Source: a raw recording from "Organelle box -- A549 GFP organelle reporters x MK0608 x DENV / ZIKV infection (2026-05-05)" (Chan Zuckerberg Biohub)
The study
Live human A549 lung adenocarcinoma cells, each well carrying one GFP organelle marker and one mCherry virus reporter, are imaged in 3D with or without dengue or Zika virus, and with MK-0608 (an inhibitor of viral genome replication) or its solvent DMSO.

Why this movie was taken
It is one of 16 fields of well F2, the uninfected DMSO control, for comparison with uninfected MK-0608 (F3) and Zika plus DMSO (F4) wells. Top left: GFP-TOMM20, mitochondrial outer membrane, as a maximum projection that may not span the whole cell depth. Top right: label-free phase, one plane. Bottom left: mCherry pAL17, a Zika translocation sensor; from general knowledge, such sensors sit in the endoplasmic reticulum and move into the nucleus once cut by viral protease. Bottom right: merge, GFP green, mCherry magenta. Only 4 frames, at 0, 6, 12 and 18 h after the first; cells can move, divide or detach unseen between them. Spinning-disk confocal, 0.353 µm per pixel, fixed contrast, gamma 0.7; bright parts can saturate. No correction for bleaching, drift or focus. Fields may overlap and are not independent replicates. The field was not chosen for its content and may be uneventful.

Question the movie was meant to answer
Without virus or drug, what do the cells, their mitochondria and the reporter signal look like over 18 h, and does any of it change?

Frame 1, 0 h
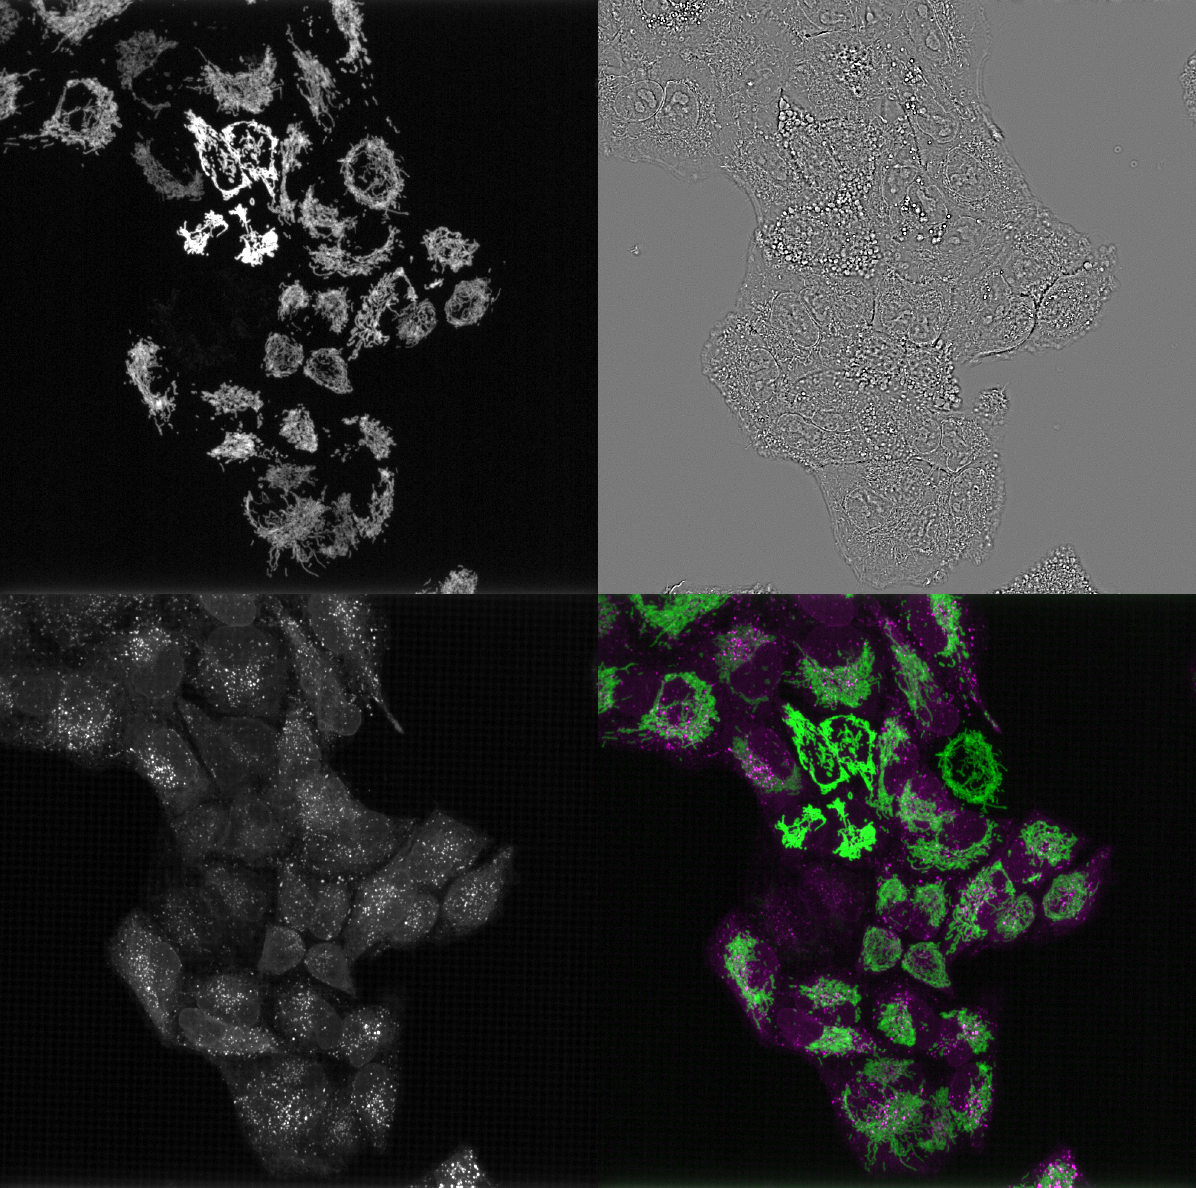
These A549 cells form a cohesive epithelial island with thin, spread margins facing open substrate. Their mitochondria normally fuse, divide and travel along microtubules, and TOMM20, a receptor of the outer-membrane import machinery, outlines them. The pAL17 sensor should stay outside the nucleus until a viral protease cuts it. With neither virus nor drug, this well asks how much mitochondrial shape and sensor location vary on their own.

At the start the colony looks healthy: most cells hold filamentous mitochondria gathered around or to one side of the nucleus, with looser threads reaching outward. A few neighbouring cells have far stronger TOMM20 signal and thick, clumped mitochondria, while another region is almost unlabelled. This probably reflects uneven transgene expression, and high TOMM20 may itself promote clumping, though saturation also thickens them. Two small, compact neighbours with smooth sensor signal and few puncta may be recent daughters, but no division was seen.

The sensor is diffuse plus bright, often perinuclear puncta, possibly mCherry persisting in lysosomes. Several nuclei already show faint smooth signal, so nuclear mCherry alone cannot indicate infection. One cell with well-labelled mitochondria has almost no sensor and could not report cleavage. Phase-bright granules crowd some cells, perhaps lipid droplets or lamellar-body-like vesicles.

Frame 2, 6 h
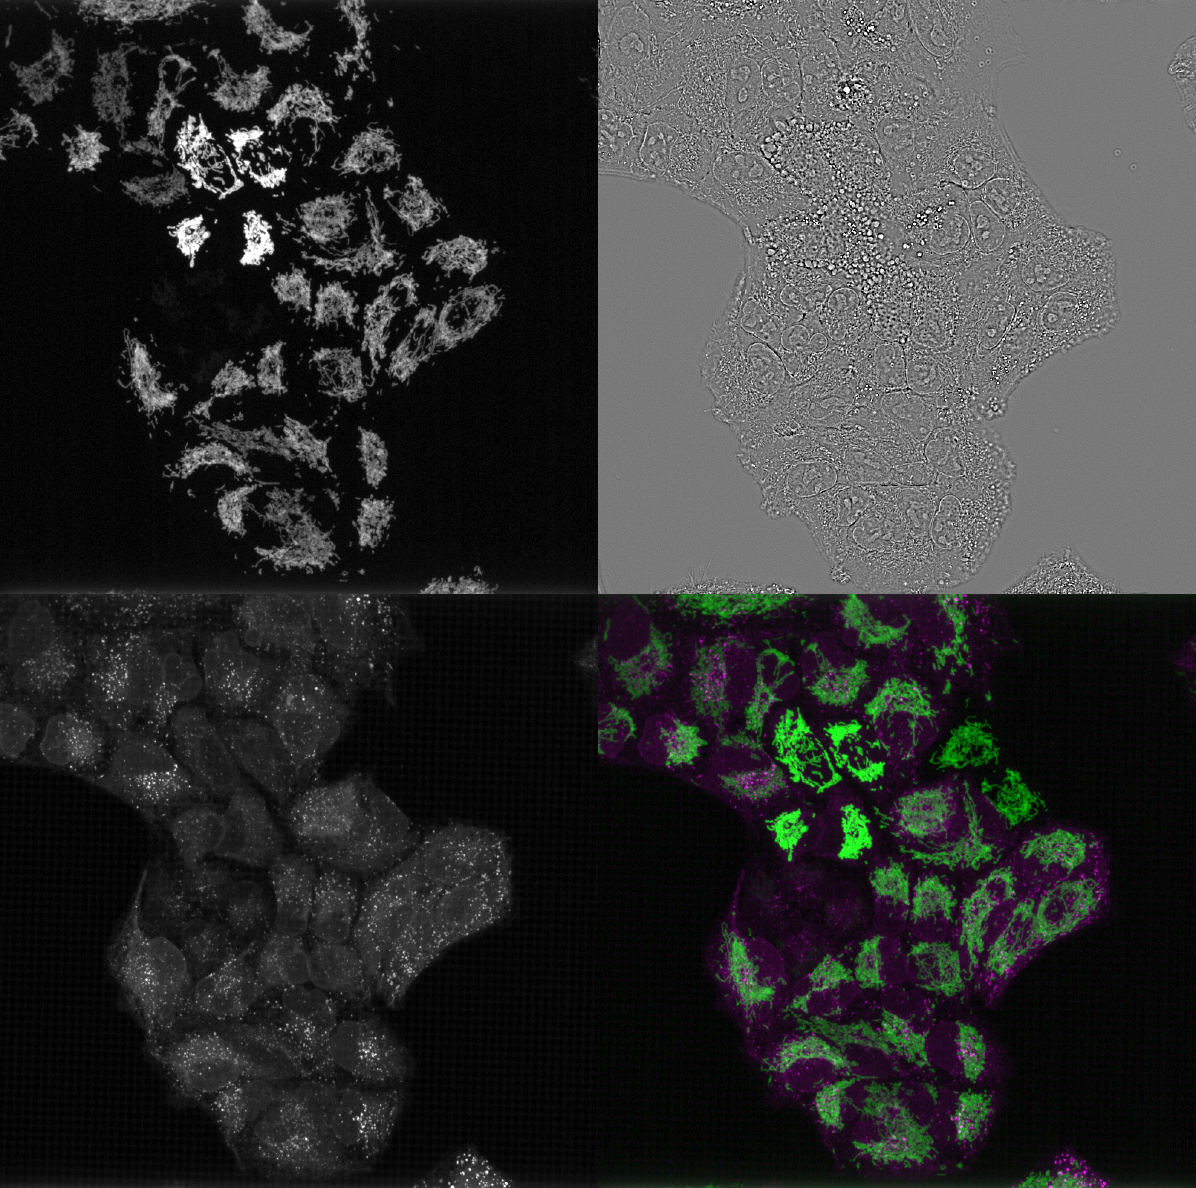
The island is growing by division as well as spreading, and it covers roughly a tenth more substrate than at the start. Where one sensor-poor cell with a single nucleus sat at the edge, two adjacent sensor-poor cells now carry ordinary filamentous mitochondria; this rare shared trait makes them probable daughters of an unseen division. The nearly TOMM20-unlabelled patch has also proliferated: its two nuclei have become four sets, each with its own small sensor cluster, so both of its cells probably divided and passed on their low expression. Some of these nuclei are lobed or have a small round companion. In HeLa cells, micronuclei and nuclear buds can form from lagging chromatin or chromatin bridges in mitosis [PMC2851613], so imperfect chromosome segregation is a reasonable guess here without any virus.

The two compact neighbours noted earlier remain in contact and have begun to flatten, losing the granules that covered them. Cells in the lobe beyond the nearby notch have spread into a smoother margin; their mitochondria are more drawn out and their sensor puncta more dispersed, probably as organelles follow a flattening cytoplasm along microtubules.

The four strongly labelled cells keep their high TOMM20 and their clumps, which shows no clear loosening. Sensor in nuclei stays faint. A cluster of dark granules in phase lies over the mitochondria-rich side of an intact neighbour and was already present more faintly, so it is probably part of that living cell.

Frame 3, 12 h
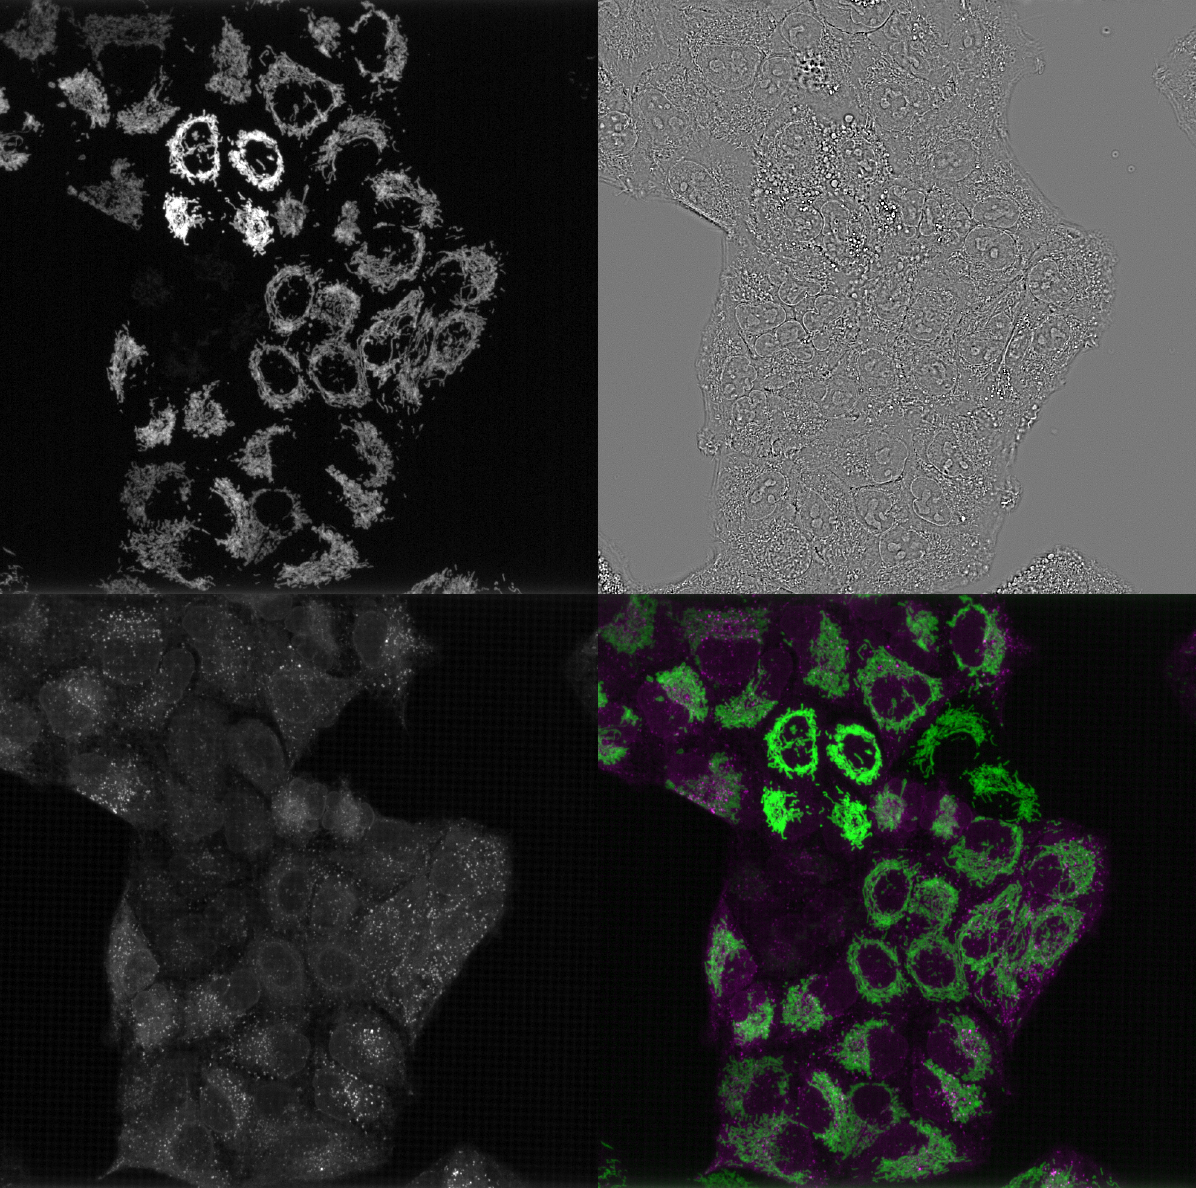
The colony keeps proliferating and spreading. Beside the right-hand notch, the large sensor-rich cell has been replaced by two compact, sensor-bright cells with small mitochondrial clusters, probably daughters that each inherited mitochondria and sensor. Their nuclei are abnormal: each is split into several rounded lobes or separate small nuclei, outlined by faint sensor at the nuclear envelope, as if chromosomes had been parcelled unevenly after a faulty division that was not itself seen. Their bright sensor lies in the cytoplasm packed beside these lobes, and the lobes are less than half as bright, so the sensor has not moved into the nucleus.

The island's lower end has broadened over free substrate as cells there rearranged, and their mitochondria form crescents beside the nuclei.

Mitochondria in several central cells, including the upper strongly labelled pair and the two formerly compact neighbours, now mostly ring the nucleus instead of crossing it. Those neighbours have clearly spread, which favours flattening that pushes mitochondria aside, but a shifted focal range missing those above or below the nucleus could add to it; phase nuclei are also sharper and granules fewer.

The sensor-poor pair persists, and the TOMM20-poor group still has four sets of lobed nuclei, supporting heritable expression differences. No nucleus clearly gains sensor. The dark granule cluster still sits over the mitochondria of an intact cell, which argues against that cell dying.

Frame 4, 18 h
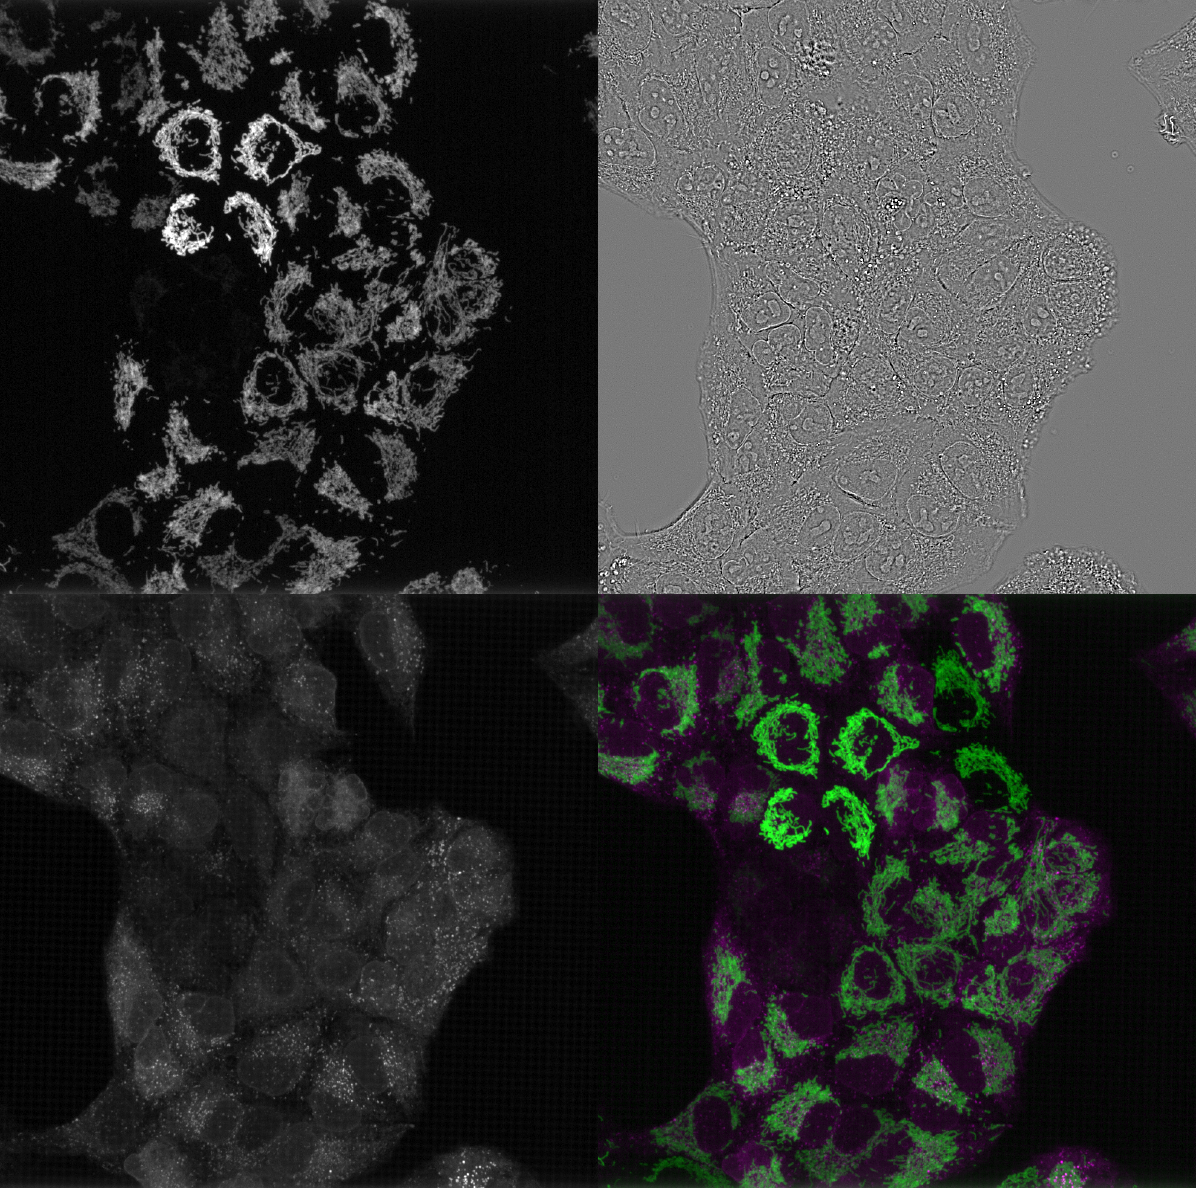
The colony keeps dividing and closing gaps. Beside the left-hand notch, two compact, dim mitochondrial clusters now occupy the place of one spread, weakly TOMM20-labelled cell, and both cells contain sensor puncta; they are probably daughters sharing inherited mitochondria and sensor. In the right-hand lobe, one cell with a single large nucleus and a mitochondrial crescent has been replaced by two rounded neighbours divided by a distinct border, each with mitochondria around and across its nucleus, a second probable division. The sharp left-hand notch has become a smooth concave edge, and a tapered cell at the lower corner spans toward neighbouring cells; spreading, perhaps with actomyosin tension along the margin, would explain both.

Mitochondria remain filamentous, with especially long threads in the right-hand lobe. The lower strongly labelled pair's clumps have opened into crescents, while two lower central cells again show filaments across their nuclei. The earlier rings were therefore reversible rearrangements or focal effects, not lasting remodelling.

The two sensor-bright cells beside the right-hand notch remain compact, and their nuclei are still broken into several lobes wrapped around a bright cytoplasmic centre. The lobes stay about half as bright as that cytoplasm, so the shape persists without sensor entering the nucleus. Failed chromosome segregation probably explains it better than crowding. Elsewhere no nucleus clearly gains sensor. Uninfected controls thus vary through growth, crowding, expression and nuclear shape.

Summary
Without virus or drug, the A549 cells behave as a growing, cohesive epithelium: they spread from about 53% to 70% of the field in 18 h, probably divide between frames, and redistribute mitochondria as each cell changes shape. At 0 h most cells have filamentous, perinuclear TOMM20-labelled networks; four neighbours have very strong signal and thick clumps. By 6 h one sensor-poor edge cell has become a probable daughter pair, the two cells of the TOMM20-poor patch have become about four, some with lobed nuclei, and cells in the right-hand lobe have flattened with dispersed sensor puncta. By 12 h the lower island has broadened, a sensor-rich cell has been replaced by two compact cells with multilobed nuclei, and many central mitochondria ring the nucleus, an effect that flattening or focus could produce. By 18 h two more probable daughter pairs have appeared, some rings have filled in, long threads occupy the right-hand lobe, and a tapered cell extends from the lower corner. TOMM20-rich, TOMM20-poor and sensor-poor cells persist throughout, suggesting stable, inherited expression differences. Division, mitochondrial fusion and fission were never directly seen.

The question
The movie answers partly. All four frames show a spreading colony with mostly filamentous mitochondria and sensor that is diffuse plus punctate; there is no widespread mitochondrial fragmentation or nuclear gain of sensor. A Zika-infected field of the same series, by contrast, has many nuclei brighter than their cytoplasm by 12 and 18 h, so this readout can detect the change. Change does occur here: cells rearrange and probably divide (0–18 h), mitochondria shift between networks, rings and crescents (clearest at 12 and 18 h), and the lower pair of strong TOMM20 cells opens its clumps by 18 h. Bright sensor puncta fall by about a third while the diffuse signal barely dims, so uniform bleaching alone explains this poorly; turnover, dilution or focus may contribute, and two other control fields keep their number of puncta. The two sensor-bright cells at 12–18 h hold their signal in cytoplasm beside lobed nuclei, which could be mistaken for cleavage at low magnification. Six-hour gaps, focal uncertainty and one field prevent measuring division rates, and this movie alone cannot show drug or virus effects.

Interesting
1. The four strongly TOMM20-labelled cells lie within a granule-rich patch at 0 h, and its granules diminish by 18 h while the TOMM20 clumps spread out. Excess TOMM20 might stress cells, or thick cells might simply hold more of both. Confidence is moderate for the overlap, low for a link, since two compact cells with ordinary labelling were also granule-rich and lost their granules as they flattened by 6 h, and fading from display saturation makes the clumps look thinner. Sort cells by TOMM20 level and stain lipid droplets, lamellar bodies and lysosomes.

2. Sensor puncta in the right-hand lobe go from clustered to scattered toward the margin between 0 and 12 h. If lysosomal, where mCherry is known to persist [PMC3931630], they may be moving outward on microtubules as cells spread. Confidence is moderate for dispersal, low for identity. Test with LAMP1 labelling, rapid imaging and nocodazole.

3. Lobed or multiple nuclei appear in both a TOMM20-poor group (by 6 h) and a sensor-bright pair (by 12 h), each replacing fewer cells. Lagging chromatin and chromatin bridges in mitosis can produce micronuclei and nuclear buds [PMC2851613], so faulty segregation is probable, though its cause, including imaging light, reporter load or A549 aneuploidy, is unknown. Confidence is high for the shapes, moderate for a mitotic origin. Similar shapes in another uninfected field mean nuclear lobing should not be read as a viral effect without controls. Test with a histone marker and imaging every few minutes, with and without illumination.

